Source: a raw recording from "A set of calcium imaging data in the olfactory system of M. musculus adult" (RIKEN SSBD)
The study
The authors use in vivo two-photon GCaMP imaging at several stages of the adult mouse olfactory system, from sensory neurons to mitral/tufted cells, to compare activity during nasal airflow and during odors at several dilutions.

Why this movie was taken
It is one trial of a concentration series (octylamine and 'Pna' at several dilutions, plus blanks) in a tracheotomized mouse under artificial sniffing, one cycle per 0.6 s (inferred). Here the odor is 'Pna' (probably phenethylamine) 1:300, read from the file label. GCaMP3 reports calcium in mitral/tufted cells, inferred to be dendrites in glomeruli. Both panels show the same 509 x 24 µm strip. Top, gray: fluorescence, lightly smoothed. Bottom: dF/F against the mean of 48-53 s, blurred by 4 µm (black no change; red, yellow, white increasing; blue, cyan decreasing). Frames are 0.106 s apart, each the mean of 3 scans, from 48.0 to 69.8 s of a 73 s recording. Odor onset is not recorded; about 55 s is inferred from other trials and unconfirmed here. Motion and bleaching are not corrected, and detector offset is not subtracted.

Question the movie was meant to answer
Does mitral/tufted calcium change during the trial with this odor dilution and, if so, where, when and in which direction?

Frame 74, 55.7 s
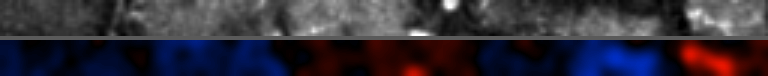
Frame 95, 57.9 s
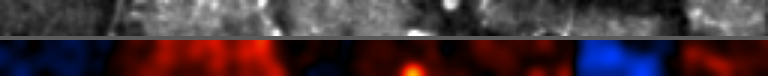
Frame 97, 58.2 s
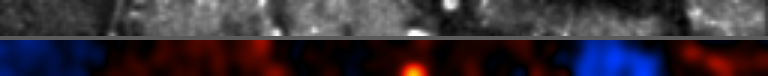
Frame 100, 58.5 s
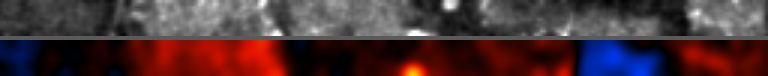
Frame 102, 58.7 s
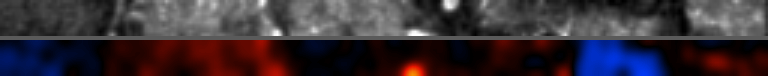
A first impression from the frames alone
Odor-period suppression erases the tuft's sniff-period pulses as well as lowering its level. Seen: from about 55.2 s the tuft sinks to about 15% below baseline with sharp borders and holds there for some ten sniff cycles. Its ordinary 10% pulses shrink to a faint ripple, while the patch across the gap keeps pulsing. Inference: simple subtraction of drive would leave the pulses on a lower level, so their loss suggests firing is clamped near zero, or that the airflow input itself is gated. The level during suppression may then approximate the zero-firing level, which would mean resting airflow-driven firing supplies a sizeable part of the baseline signal. Interneuron inhibition and lost sensory drive are not separable here.

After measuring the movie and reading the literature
Odor silences a glomerulus's sniff-by-sniff calcium pulses
In one spot of one mouse's olfactory bulb, two strong odors almost completely stopped the small calcium pulse that normally comes with every sniff and lowered the resting signal, while a neighbouring spot kept pulsing.

What cannot be tested here comes first: there is no airflow-off reading, spike record, sensory-terminal image, drug or repeat trial, so the cause is open.

Seen. In 2 of 4 odor trials, and 0 of 1 blank, one bright mitral/tufted tuft in one mouse nearly loses its sniff pulses. With Pna 1:300 the 1.67 Hz amplitude is 0.105 before, 0.009 during and 0.089 after odor, with noise up to 0.010. The level falls 28% in the gray panel and 17% in the dF/F panel, and both panels give the same pulse loss (ratio 0.08 and 0.10). Octylamine 1:100 does the same (-30%, 0.107 to 0.015); 1:900 and 1:2700 do not. The neighbour is excited and its pulses grow (0.077 to 0.114), so sniffing did not stop.

Processing is not the cause. Averaging three scans keeps 95% of a 1.67 Hz signal before and during odor alike. Two hundred sub-regions agree. Landmark brightness, image shift and tuft texture argue against motion or gross defocus.

Inferred. The simplest reading, about 0.65, is that strong odor silences a resting discharge largely locked to sniffing. The first odor sniff is already blunted, then the signal decays (0.54 s; octylamine 0.40 s) to a flat floor below the usual troughs. The resting pulse is 0.38 and 0.36 of the mean above that floor. One brief burst per sniff would allow about 0.35 and 0.46 at the fitted decay times (from the formula), so the check is permissive, not decisive.

Against or limiting. The first reader's argument fails: subtraction with a firing threshold also erases pulses, so clamp, gate and subtraction look alike. Pulse and level can part company: another region in octylamine 1:100 loses late pulses at -2% level, and the right glomerulus at 1:2700 falls to 30% at -3%. Whether the tuft loses more pulse than its level predicts is unresolved; Pna fits scaling, octylamine leans to extra loss. GCaMP3's weak low-calcium response could hide firing. The tuft is not unique: 3 of 24 region-by-odor cases lose over 75% of their pulses, against 0 of 6 in the blank. The blank itself is imperfect, with another region rising 34%. Floors cannot be compared across movies.

Inhibition and reduced sensory drive remain about equally possible. The probable source paper, including Fig 6/S6, was not open. The nearest paper opened, PMC4254087, already shows odor inhibition of breathing-entrained mitral firing. What is added is one measured glomerular calcium example with two odors.

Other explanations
1. Reduced sensory drive versus interneuron inhibition: both fit; not separable here, about even. For inhibition: other regions are excited in the same trials (right +22% in Pna; x490-560 +62% in octylamine 1:100). For reduced input: elsewhere suppressed mitral/tufted calcium was very rarely seen where glutamate was excitatory, and suppression was similarly common in both signals in awake mice; in anesthetized mice calcium suppression was more common than glutamate suppression (1.8% vs 0.7%), which favors inhibition.
2. Indicator floor: GCaMP3 responds weakly at low calcium (established knowledge), so reduced firing could persist unseen. The excess loss in octylamine fits. About 0.25, not excluded.
3. Global loss of airflow: excluded as sole cause in the 2 trials; right-patch pulses grow 0.077 to 0.114 and 0.084 to 0.097. But several regions weaken together in octylamine 1:100 (ratios: left 0.21, x150-270 0.51, x296-400 0.70), so a partial regional change of input is possible.
4. Motion, focus, bleaching: unlikely (<0.05); see artefact checks, recovery in about 1 s and dilution dependence. Small local z shift not formally excluded.
5. Cancellation among dendrites: unlikely; 200 sub-ROIs all have ratio 0.29 or less in Pna.
6. Smearing of pulses into tonic firing: would not lower the level; not the tuft's pattern.

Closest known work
NEAREST OPENED: PMC4254087, urethane-anesthetized rat mitral cells, most strongly entrained to breathing within bursts; inhibition by odor was evident only when cells were active, and one cell stayed inhibited through 40 s of odor then resumed promptly. Same: odor silences a breathing-entrained resting discharge for as long as it lasts. Left as new: glomerular calcium rather than spikes, pulse depth measured, loss by two amines in one tuft, one mouse.
- PMC8059884 (opened): glutamate and calcium of mitral/tufted glomeruli; suppressive responses in both. Differs: passages read do not quantify loss of resting sniff pulses.
- PMC6597857 (opened): artificial inhalation at 0.25 Hz, GCaMP6f; detecting suppression depends on resting activity; cites about a third of mitral/tufted cells suppressed.
- PMC7378796 (opened): baseline sniff-locking, and separately inhibitory odor responses.
- PMC11908152 (opened): suppressed mitral/tufted glomeruli, more suppression with more excitation; awake mice.
- PMC3610170 (opened): clean-air sniff-locked signals.
- PMC3432043 (opened): odor changes respiration-related discharge patterns.
- PMC7335155 (opened): sensory-neuron antagonism; mentions inhibitory responses.
- PMC6474342 (Economo 2016): tried, not open.

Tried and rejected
- Absolute floor across trials: rejected. Raw tuft baselines differ (0.384-0.479); octylamine 1:900 at 65 s has raw level 0.328 with pulses 0.033, below Pna's suppressed 0.345. Only within-trial levels are compared.
- Pooled level-versus-pulse fit over unsuppressed windows is uninformative (r = 0.51).
- Overlapping-window extrapolation (predicted 0.005 and 0.002) did not survive bootstrap with non-overlapping windows.
- Matching the pulse/mean ratio with tau = 0.5 s: withdrawn; at each trial's fitted tau the match is looser.
- Uniqueness of the tuft: rejected. Among 24 region-by-odor-trial cases (6 regions x 4 odor trials) pulses fall below 25% of baseline in 3: tuft twice, and the left region (x5-95) in octylamine 1:100 (ratio 0.21, level -15%); 0 of 6 in blank. In the late window x296-400 in octylamine 1:100 also qualifies.
- Blank as clean control: only in part. x150-270 rises 34% at about 56 s in the blank, so some stimulus, valve or airflow event occurs there. The tuft is not suppressed in it.

